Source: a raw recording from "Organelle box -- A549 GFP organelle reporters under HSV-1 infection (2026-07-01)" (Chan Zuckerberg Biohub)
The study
Live A549 human lung adenocarcinoma cells, each well carrying one GFP-tagged organelle marker, are filmed uninfected or after adding mCherry-tagged herpes simplex virus 1 (HSV-1) at MOI 3, on a spinning-disk confocal.

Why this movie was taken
It is one of 16 fields from the infected well B2 for the chromatin marker H2BC21; uninfected controls are in well A2. Nobody chose it for what it shows, and it may be uneventful. Four panels show one field: top left, GFP-H2BC21 (chromatin; maximum projection, which may not span the full cell depth); top right, label-free phase, one plane; bottom left, the virus's mCherry, which fills infected cells, one plane; bottom right, Hoechst (DNA), one plane. There are 7 frames, at 0, 3, 6, 9, 12, 15 and 18 h after virus was added; 0.351 µm per pixel. Cells can move, divide or detach unseen between frames. Contrast is fixed, with gamma 0.7 on fluorescence; the brightest parts can saturate. Bleaching, drift and focus are not corrected. Fields of one well may overlap and are not independent replicates.

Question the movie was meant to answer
Do the chromatin marker, the DNA stain, cell shape and the viral mCherry signal change over 18 h after virus is added, and if so when and in which cells?

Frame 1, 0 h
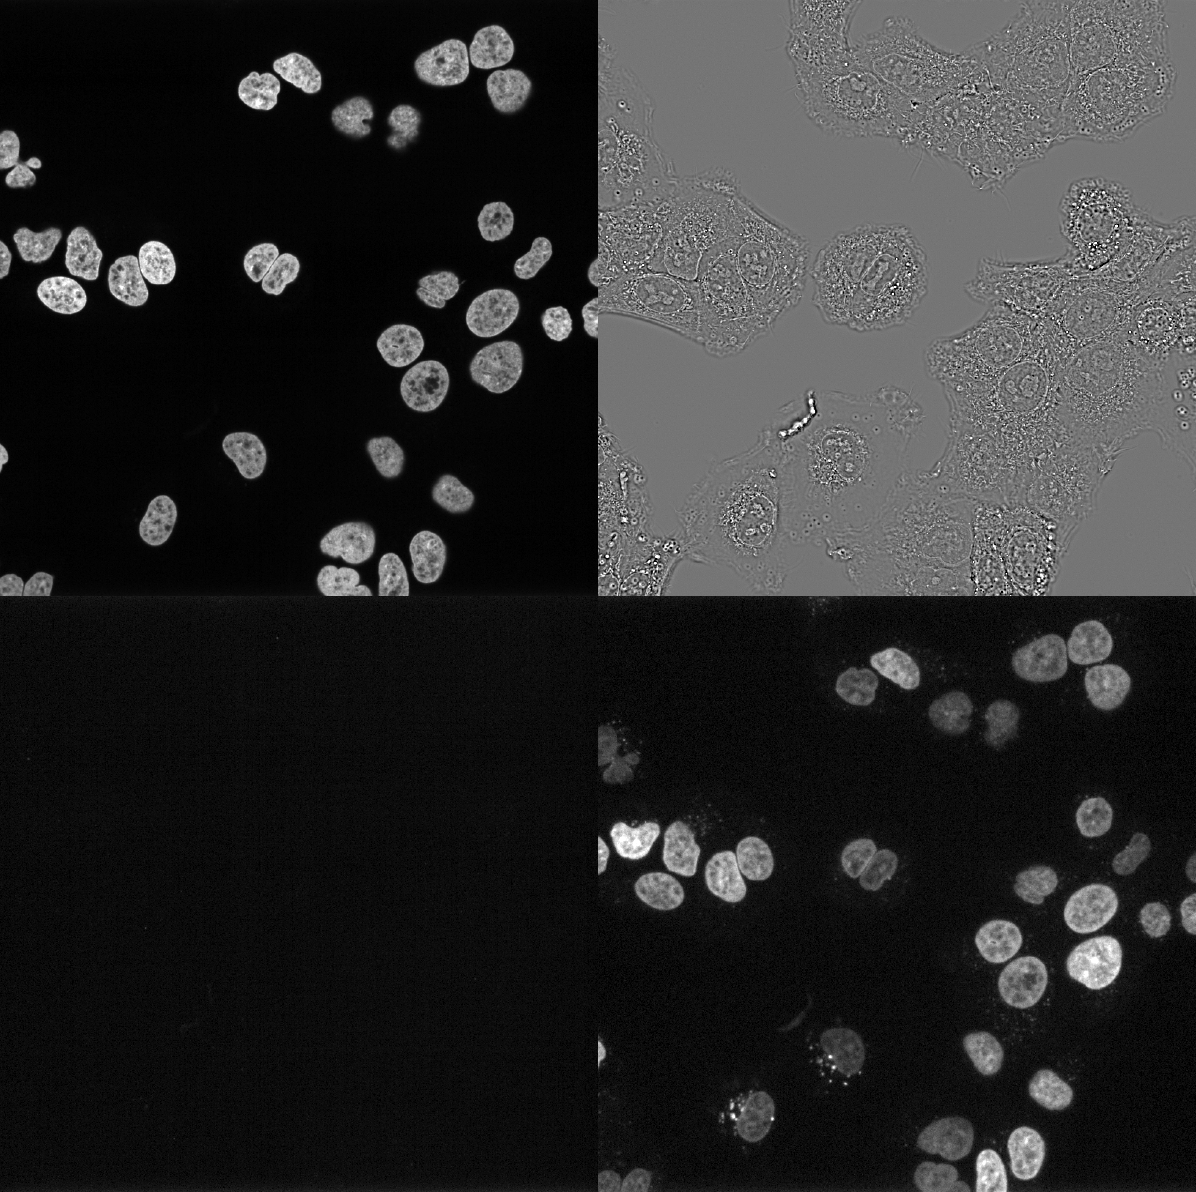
These are A549 lung epithelial cells growing as flat islands, and the question is what HSV-1 does to their nuclei. H2BC21 is a core histone, so its GFP tag marks DNA wrapped into nucleosomes, while Hoechst reports the DNA itself. From other work, HSV-1 capsids travel to nuclear pores and release their genome into the nucleus. There, viral genes are expressed in a cascade and replication compartments grow, pushing host chromatin toward the nuclear rim. The mCherry should appear only once an infected cell has made enough viral protein, so it lags entry.

At 0 h the cells look like an uninfected interphase population. mCherry is at background everywhere, which shows no detectable viral expression but cannot exclude virus already bound or entering. H2B and Hoechst fill the same nuclei with textured chromatin, interrupted by dark holes that are probably nucleoli. Most cells are spread and in contact, with thin margins. The isolated, compact cell or pair holds two closely apposed nuclei, either binucleate or recently divided. Lobed nuclei and small fragments at the left edge show that irregular nuclei precede any viral effect. Two cells also carry cytoplasmic Hoechst-channel puncta, possibly dye in lysosomes, so these are not evidence of infection either.

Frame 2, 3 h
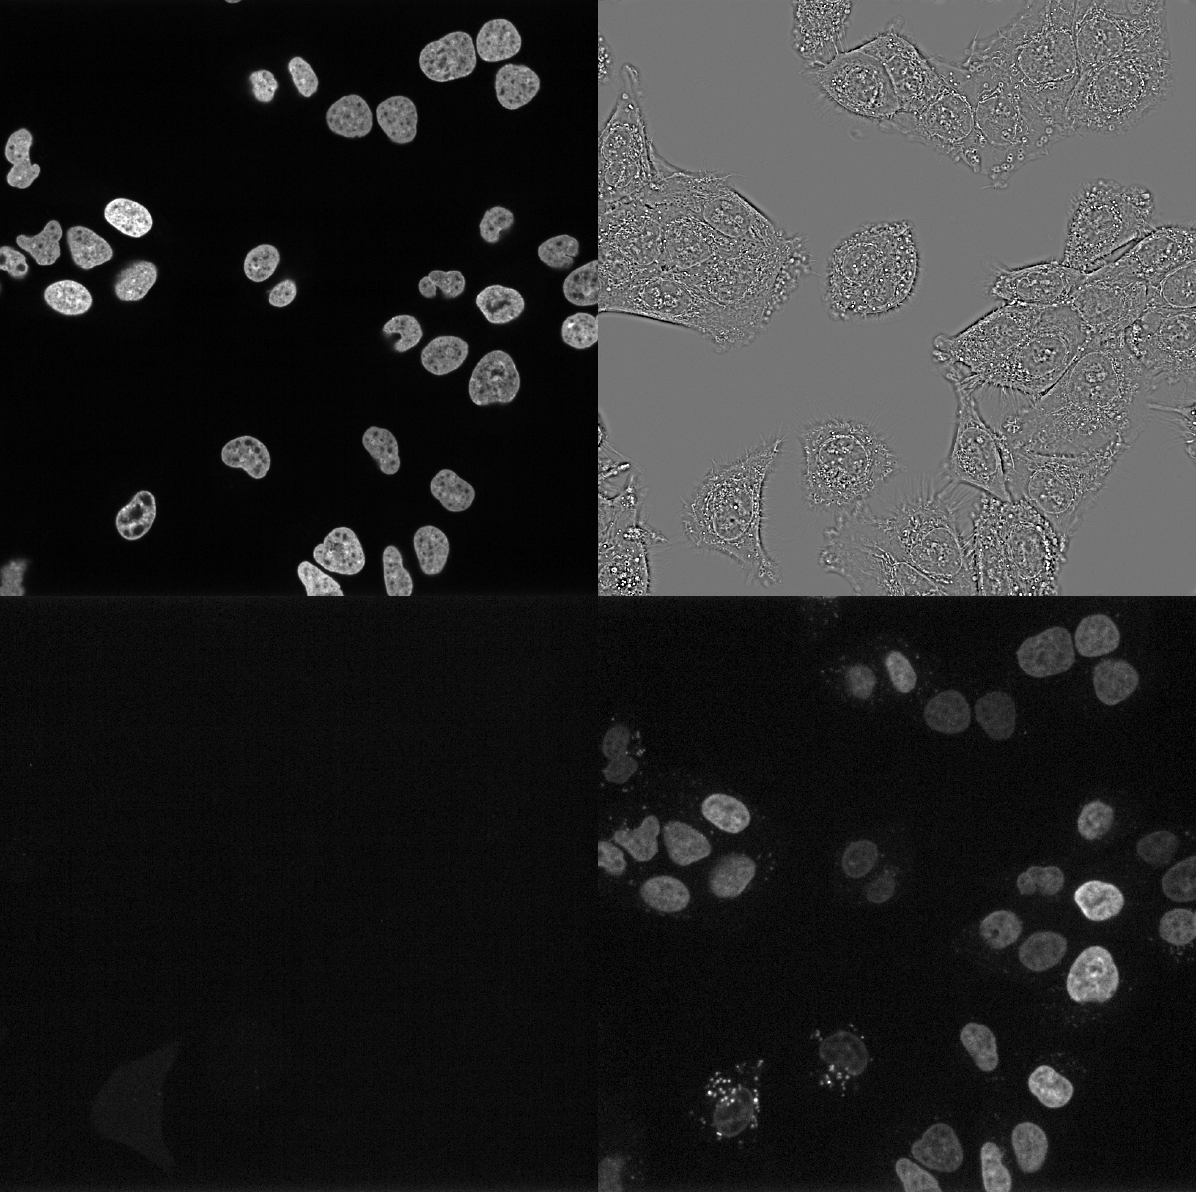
One cell has now clearly entered viral gene expression, and a second is just starting. The triangular cell at lower left is faintly filled with mCherry, its isolated neighbour is only just above background, and no other whole cell stands out. The triangular cell's nucleus is also the most remodelled: H2B, evenly textured at 0 h, now surrounds large voids and forms a brighter rim. Hoechst is similarly weak inside and stronger at the edge, so host DNA itself has been displaced rather than only the tagged histone. These voids are probably early replication compartments, perhaps alongside enlarged nucleoli; a viral DNA or protein marker would be needed to tell. The neighbour's H2B is only slightly more open, so reporter and chromatin are both at an early step there.

Many mCherry-negative cells have pulled in their thin margins, and cell cover falls from about 66% to 61% of the field. Uninfected fields spread over the same interval, so this is more than ordinary motility: probably an early effect of virus, or of the inoculum. Nuclear Hoechst drops by more than half without matching H2B loss. It also falls, by 13–31%, in two uninfected fields, so dye redistribution, bleaching or focus is likelier than DNA loss. The isolated pair of nuclei has moved apart within one outline, which leaves open whether this is one cell or two.

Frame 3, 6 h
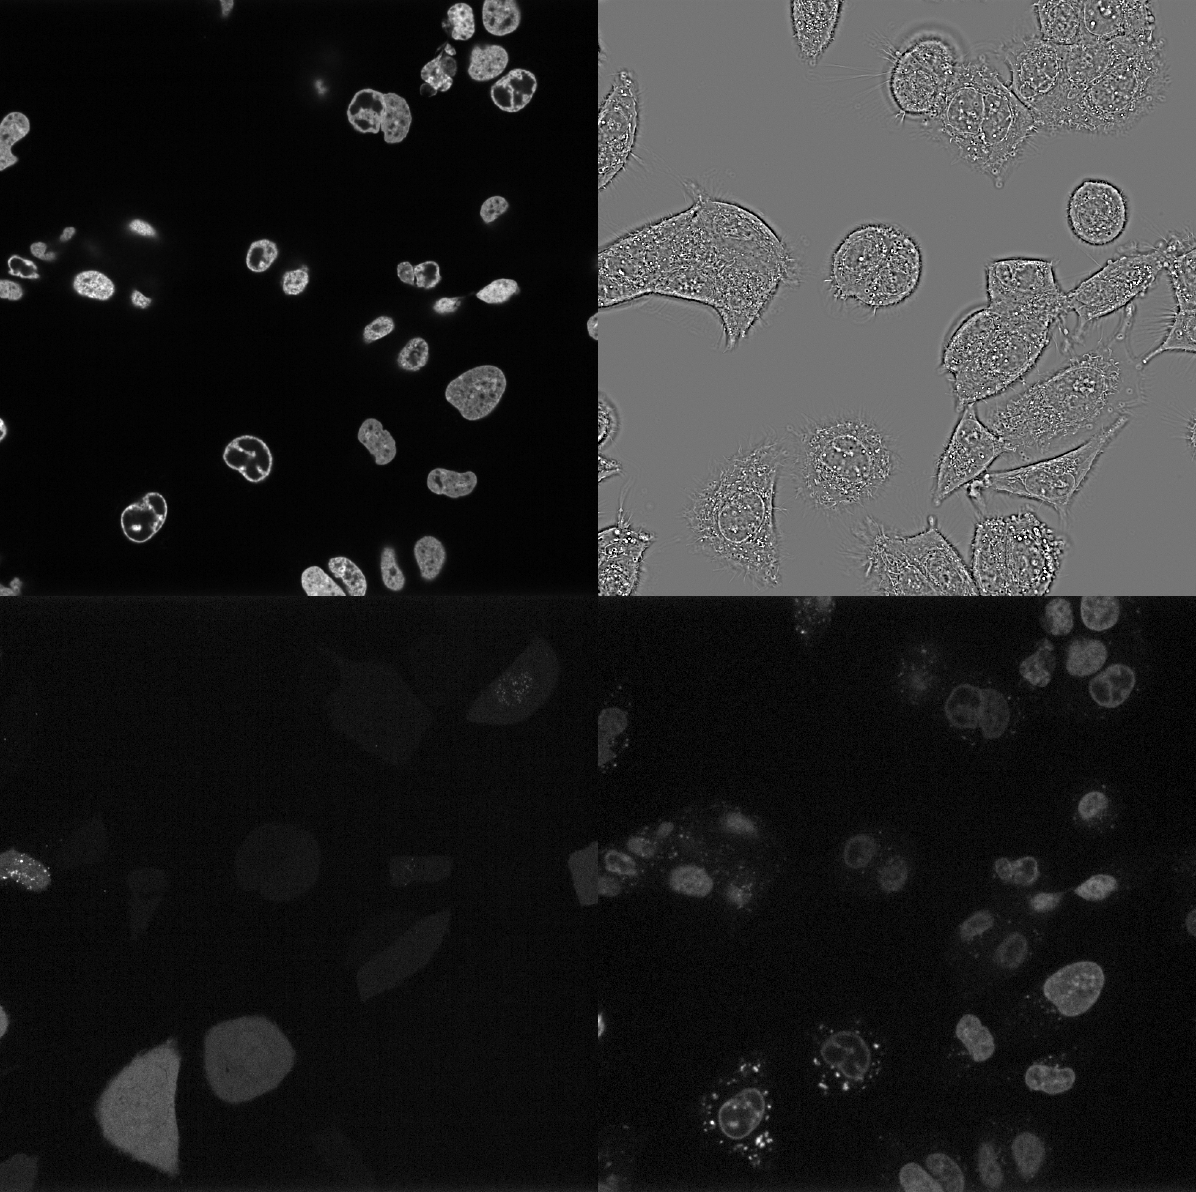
Infection has moved into full nuclear takeover in the two isolated lower cells and begun in several others. The triangular cell's mCherry has risen sharply, and its neighbour, barely above background at 3 h, is now strongly positive. In both, H2B is squeezed into a thin rim with a few strands or clumps around near-empty voids, and Hoechst follows the same pattern. Viral replication compartments are probably growing and merging there, and both nuclei have enlarged by about 15% in profile, the neighbour's losing some of its bean shape.

About half the nuclei now sit in cells with at least faint mCherry, so infection is asynchronous. The isolated pair is weakly positive and has rounded up, yet only one nucleus has a large void; perhaps the two nuclei received different numbers of viral genomes, or lie in separate cells. Two other positive cells with rimmed nuclei carry mCherry puncta of unknown identity.

Contraction is now field-wide. Cell cover is down to about 55%, and the median nuclear profile has shrunk by roughly a third since 3 h, most obviously in the left island, while uninfected nuclei keep or gain area. A nearly vanished nucleus at the top lies near a rounded cell, so it may have left the imaged depth. One rounded cell has neither detectable mCherry nor voids, so contraction may come before the reporter.

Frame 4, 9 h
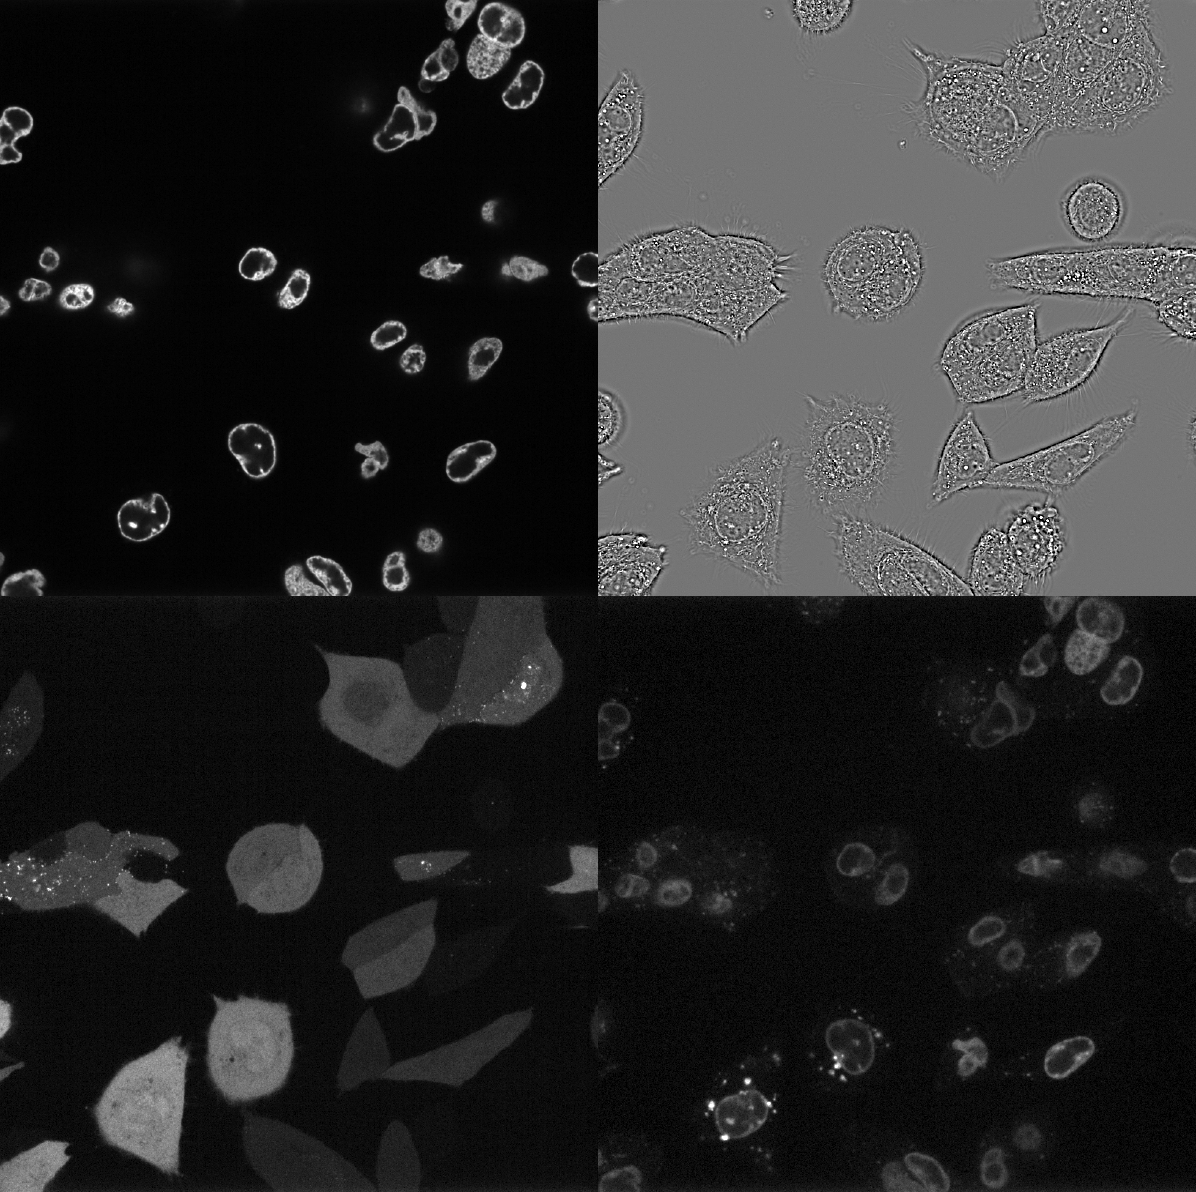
Infection has become general: most cells now make mCherry and have H2B pushed to the nuclear rim, so many that looked uninfected at 6 h were probably only at an earlier stage. The indented nucleus of the elongated cell at lower right went from even texture to a shell around one large void, with Hoechst following, consistent with replication compartments merging. In the two early cells mCherry climbs two- to threefold. Their nuclei also enlarge by a further 12–19%, and the neighbour's internal H2B strands have largely cleared, so the nuclear space is still expanding behind an already marginated shell. In infected Vero cells, compartment growth and chromatin margination likewise go together, with nuclear swelling following (PMC6832731).

Neighbours differ sharply in mCherry along cell borders, so each runs its own clock, perhaps set by viral dose, entry time or cell state. Such a border also divides the isolated pair, which are two apposed cells; both nuclei are now hollowed.

The large spread cell at right has contracted, and its nucleus has shrunk to about half its profile and hollowed despite barely detectable mCherry, suggesting chromatin change can precede clear reporter signal. The small rounded cell remains near background; its nucleus is partly out of view.

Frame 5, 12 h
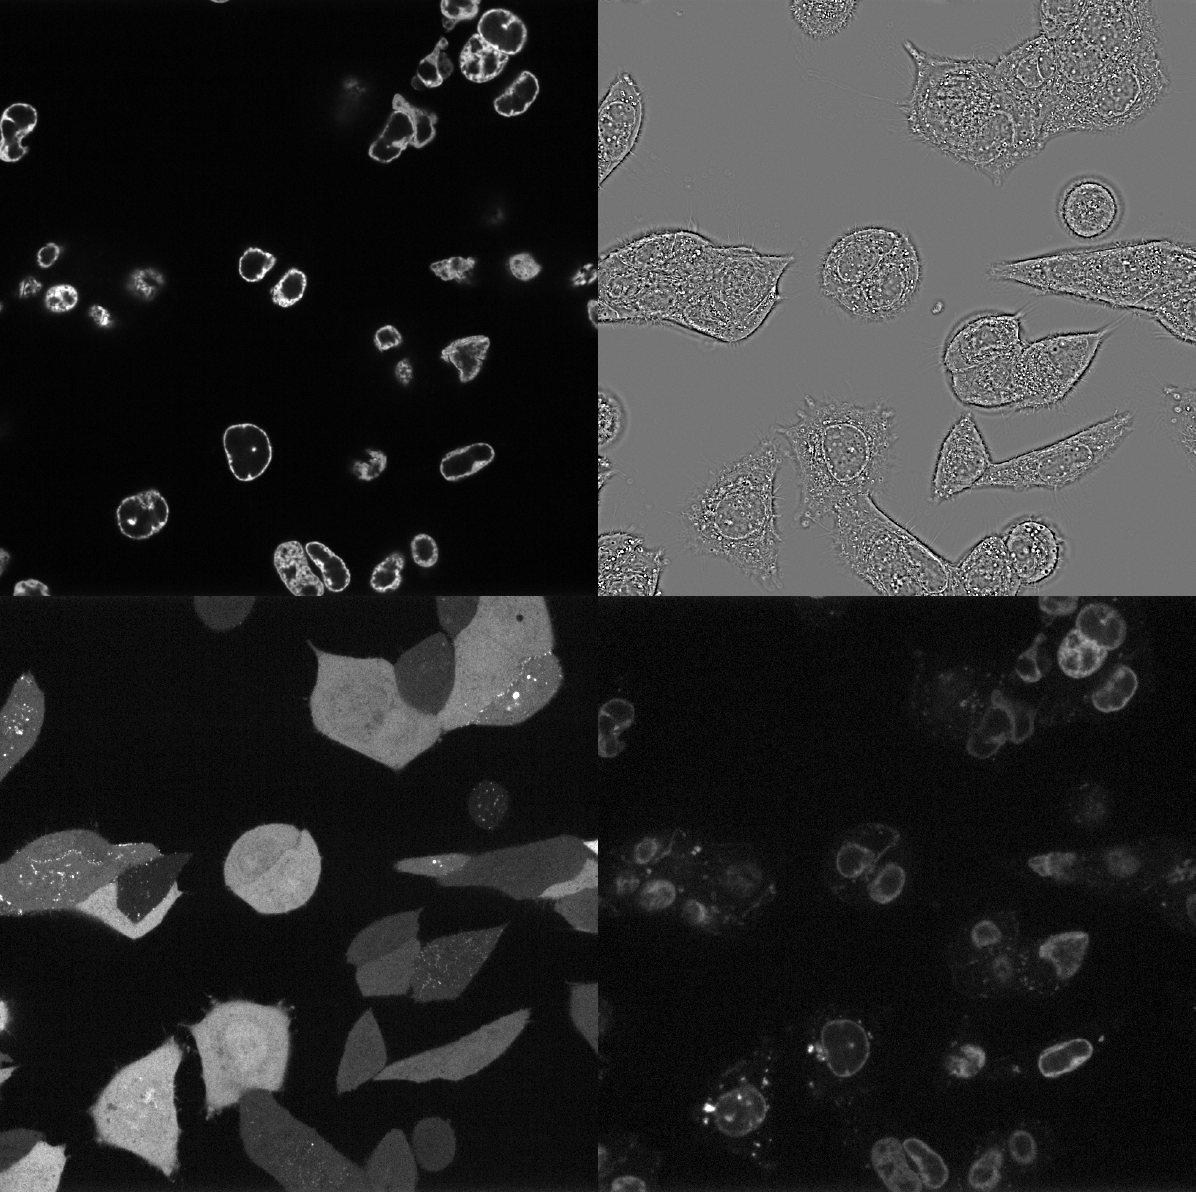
Infection is now reaching the stragglers, while the early cells approach a late state. The small rounded cell, the dark cell within the left island, the body of the long cell at right and the contracted, tapering cell beside the centre-right pair, barely positive at 9 h, all make mCherry now, so every clearly imaged nucleus lies in a positive cell. The tapering cell's nucleus is larger and more hollowed, supporting the idea that chromatin change can precede a clear reporter signal, though its earlier shrinkage did not continue. The long cell's main nucleus, in contrast, is still filled with chromatin although its mCherry has risen clearly. The rounded cell at lower right changed fastest: its blebby surface has smoothed, mCherry has appeared, and H2B went from even texture to a ring.

In the brightening top-right cluster, one finely textured nucleus has opened large voids, with Hoechst following, probably as replication compartments expand. The earliest nuclei mostly just keep thin shells. In the centre-right pair, mCherry rises only modestly from a low level while nuclear profiles shrink; one also turns grainy, so a shift in depth is likely, and weak synthesis possible.

Puncta appear in several newly positive cells and line a cell border in the left island, where they could be virions at junctions, or endosomes. Most cells remain attached, without clear widespread lysis.

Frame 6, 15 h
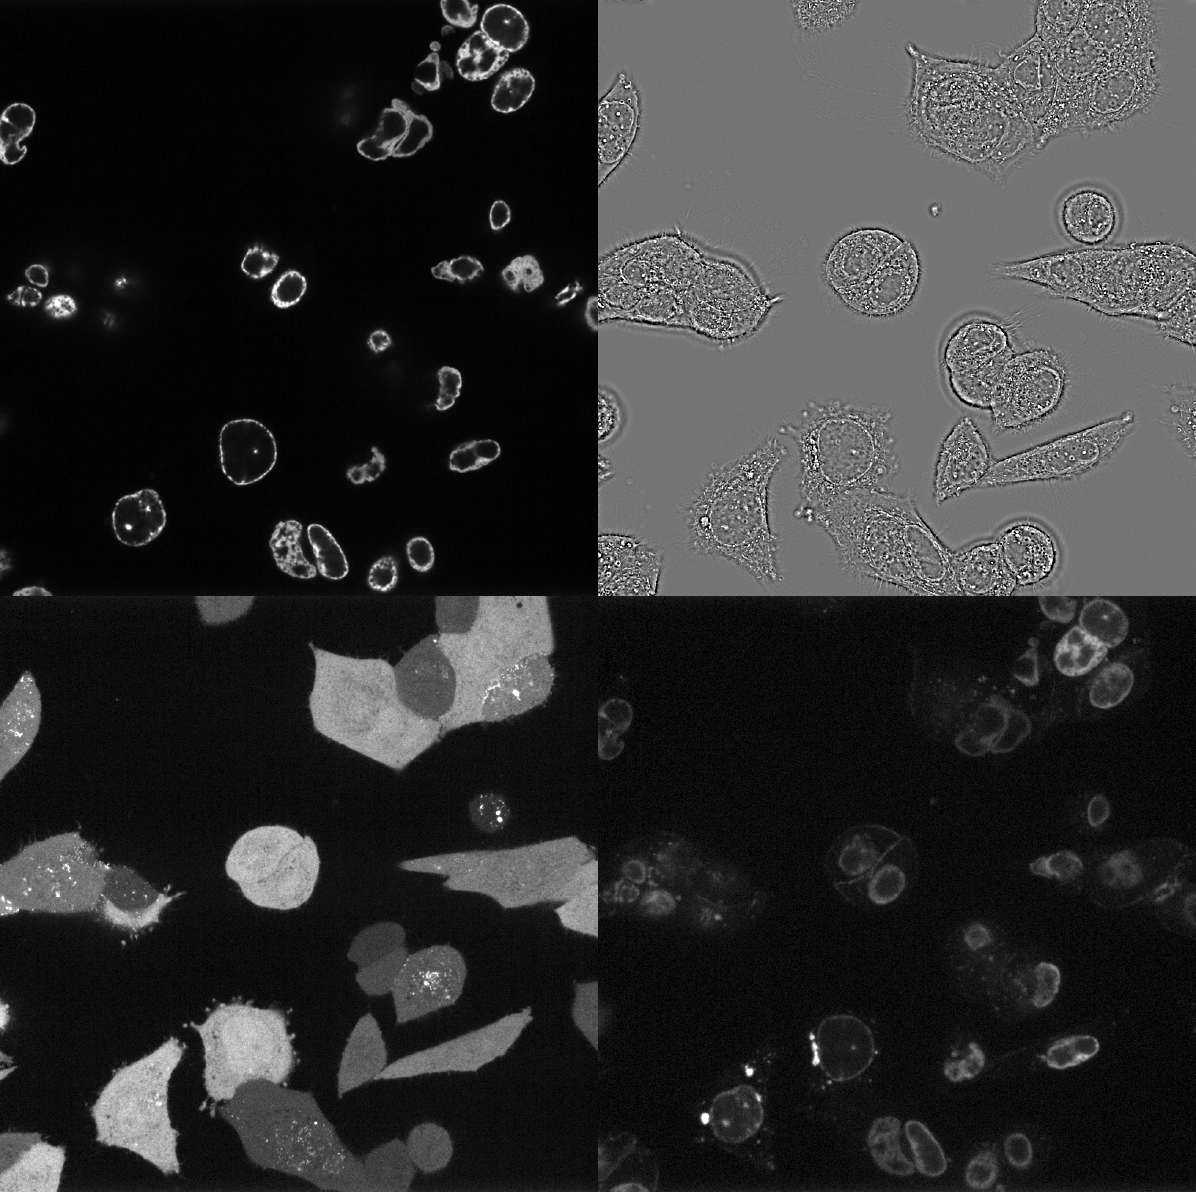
The infected cells are moving from nuclear takeover into late changes in the cytoplasm and cell shape. In the long cell at right, the tip cell's nucleus has opened a large void with a rim, partly matched by Hoechst, while the main nucleus shows only a few small holes and stays mostly filled. The main body's mCherry has risen about threefold to the level of the tip cell, so their border is gone. The tip cell did not dim, which favours the body catching up over fusion and mixing of cytoplasm, although HSV-1 can make syncytia. The left island's main body has also evened out, with the same ambiguity.

In the centre-right trio, the tapered cell has rounded, and its scattered mCherry puncta have gathered beside an indented nucleus. This is perhaps a Golgi-region assembly site, or endosomes. In fibroblasts, late HSV-1 infection likewise gathers viral glycoprotein beside the nucleus, then brings rounding, blebbing and nuclear indentation (PMC7948757). Cells of the left island also retract, leaving beaded margins, probably as adhesion and cytoskeleton fail.

The small rounded cell's nucleus is back in view as a rim, so it too is remodelled despite low diffuse mCherry, and it now holds large mCherry bodies. Both early nuclei still swell as thin shells, the neighbour's by about a third, while its cell margin blebs. These cells keep their mCherry, arguing against gross membrane rupture.

